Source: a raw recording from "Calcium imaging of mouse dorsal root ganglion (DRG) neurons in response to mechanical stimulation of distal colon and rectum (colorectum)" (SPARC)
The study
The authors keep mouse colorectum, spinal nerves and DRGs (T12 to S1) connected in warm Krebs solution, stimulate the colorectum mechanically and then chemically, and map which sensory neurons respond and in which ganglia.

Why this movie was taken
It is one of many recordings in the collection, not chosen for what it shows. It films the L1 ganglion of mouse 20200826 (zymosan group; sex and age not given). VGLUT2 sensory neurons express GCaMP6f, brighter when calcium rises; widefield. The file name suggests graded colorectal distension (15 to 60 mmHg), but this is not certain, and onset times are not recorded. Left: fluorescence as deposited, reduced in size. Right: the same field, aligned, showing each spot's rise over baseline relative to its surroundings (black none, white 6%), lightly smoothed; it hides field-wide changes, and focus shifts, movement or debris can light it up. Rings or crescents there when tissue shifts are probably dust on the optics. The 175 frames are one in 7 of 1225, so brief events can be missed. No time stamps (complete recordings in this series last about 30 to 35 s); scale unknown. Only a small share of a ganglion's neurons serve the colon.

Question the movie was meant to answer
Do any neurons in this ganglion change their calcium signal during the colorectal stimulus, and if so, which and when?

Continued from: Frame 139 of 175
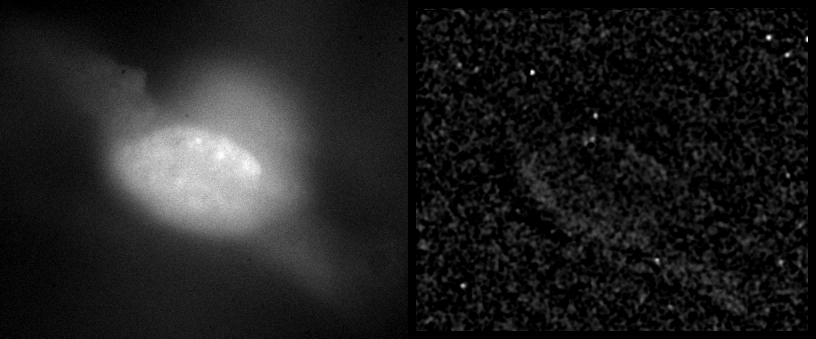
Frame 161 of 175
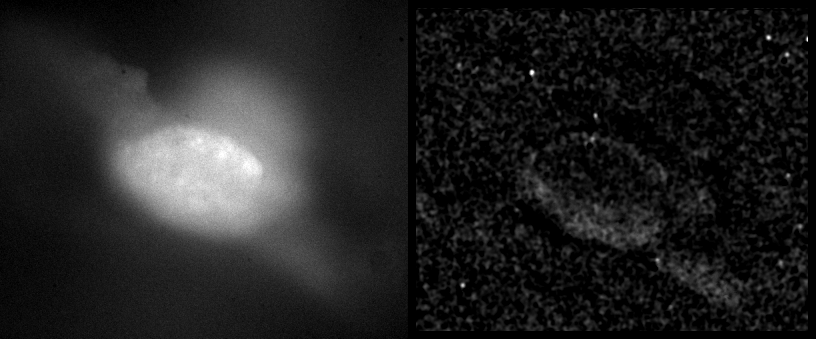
The ganglion stays in its undistended but shifted position for about four seconds, if the recording is of typical length, and no L1 neuron responds separately. The band over the lower flank and the signal in the far strand strengthen within the first second, dip, then build again. Early in the interval the ganglion makes one more small sideways jump, and the whole field, including the dim surroundings, brightens slightly. That shared brightening suggests a change in light or bath rather than calcium. Firing colonic afferents should rise as scattered round somata, yet the band remains continuous and the bright somata show no separate transient.

The arc by the bright cluster now extends along much of the upper border, and a dark margin lines the lower one. Paired edges like these fit lasting displacement of the whole ganglion, as do the persisting dust pinpoints. On the spacing of the earlier steps another pull would be due early in this interval, and no dimming like theirs comes, which fits a protocol of four steps that has ended. A faint patch beside the ganglion fluctuates without a cell outline, and weak responses within the band could still be masked.

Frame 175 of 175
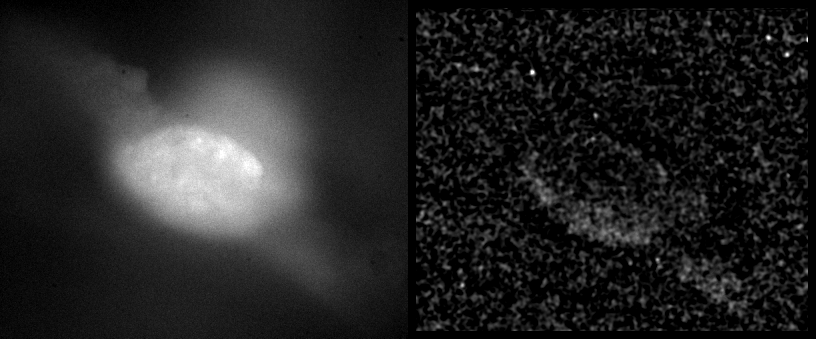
The L1 ganglion ends the recording probably undistended, with no neuron recruited on its own. Over about 2.5 seconds, if the recording is of typical length, the lower-flank band and far strand persist with only small fluctuations, and the bright somata show no separate transient. The grainier final map probably reflects less averaging at the end, not new activity. The ganglion has not returned to where it started: it remains shifted by about 4% of its length, so the strongest pull left a lasting displacement.

Across the movie, the large changes are shared by cell bodies and nerve and follow four evenly spaced holds, which also occur in other distension recordings. Colorectal distension tugging the ganglion through its nerves explains them better than scattered colonic afferents firing. I see no convincing responder. One soma-sized spot at the upper border brightened by about 4% late in the third hold, but it did not repeat clearly in the fourth. This does not show that L1 lacks colonic neurons: the strongest pulls dimmed and tilted the ganglion, sampling can miss brief transients, and deep or weak responses could be masked. Whether zymosan altered sensitivity cannot be judged here.

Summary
Colorectal stretch fires the few colonic afferents in L1. If spikes invade their somata, voltage-gated channels admit calcium and GCaMP6f brightens. Here no soma convincingly does so; instead, the whole ganglion is pulled four times on a regular schedule. Times assume a 30 to 35 s recording.

Displacements begin near frames 9, 41, 73 and 106 and end near 32, 65, 98 and 130: four holds of about 24 sampled frames (4 to 5 s), 32 to 33 frames apart. A second recording of this ganglion and a labelled distension recording from another mouse's L2 ganglion move at the same frames, while a mucosal-shear recording does not. Related work used four 5 s steps of 15 to 60 mmHg (PMC6513768). Distension tugging the nerves is therefore the likely driver, although pressure is not recorded.

The bright band over the lower flank and far strand is the resting state. Each hold weakens it; the third and fourth push cell bodies and strand below baseline, with abrupt dimming at about 13 to 15 s (frames 73 to 74) and again at 18 to 21 s (frame 106). Recovery after the third is abrupt and nearly complete in brightness; after the fourth it is slow and partial, and the ganglion ends shifted by about 4% of its length. Tilt or depth movement fits, but the ganglion loses far more light than its surroundings gain, so illumination of the tissue probably changed too.

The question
I found no convincing responder. One weak candidate, a soma-sized spot on the ganglion's upper border, rises about 4% above its neighbours over frames 94 to 96 (about 16 to 19 s), late in the third hold, and falls within a second. It lies on a moving edge and does not repeat clearly in the fourth hold. A one-frame flicker near frame 36 is no better than noise. The same search finds clear discrete responders in an L6 distension recording, so a strong response in a well-focused soma should have been seen. Brief transients between sampled frames, deep cells and weak responses during the third and fourth holds could still be missed. Few responders are expected, because far fewer distal-colon neurons lie in T13 to L1 than in L6 (PMC11263295).

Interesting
1. The ganglion's movement keeps the stimulus schedule, so it can serve as a clock for this recording. Confidence is high for an imposed schedule, and moderate for pressure acting through the nerves. Record pressure alongside, then repeat with the colorectum cannulated but not distended, or with the nerve cut.

2. The spot on the upper border may be a high-threshold colonic neuron, since it appears only in the third hold. Confidence is low. Use the full frame rate, correct for motion in depth with a calcium-insensitive reporter, and repeat the same pressure to see whether that cell fires again.

3. The blurred lobe beside the ganglion is a second mound packed with somata, resolved in the recording focused at another depth, so this movie samples only part of the L1 population in focus. Confidence is high. The edge cluster that starts brighter may hold more GCaMP6f or higher resting calcium, or simply lie in better focus; confocal stacks and ionomycin calibration would tell.

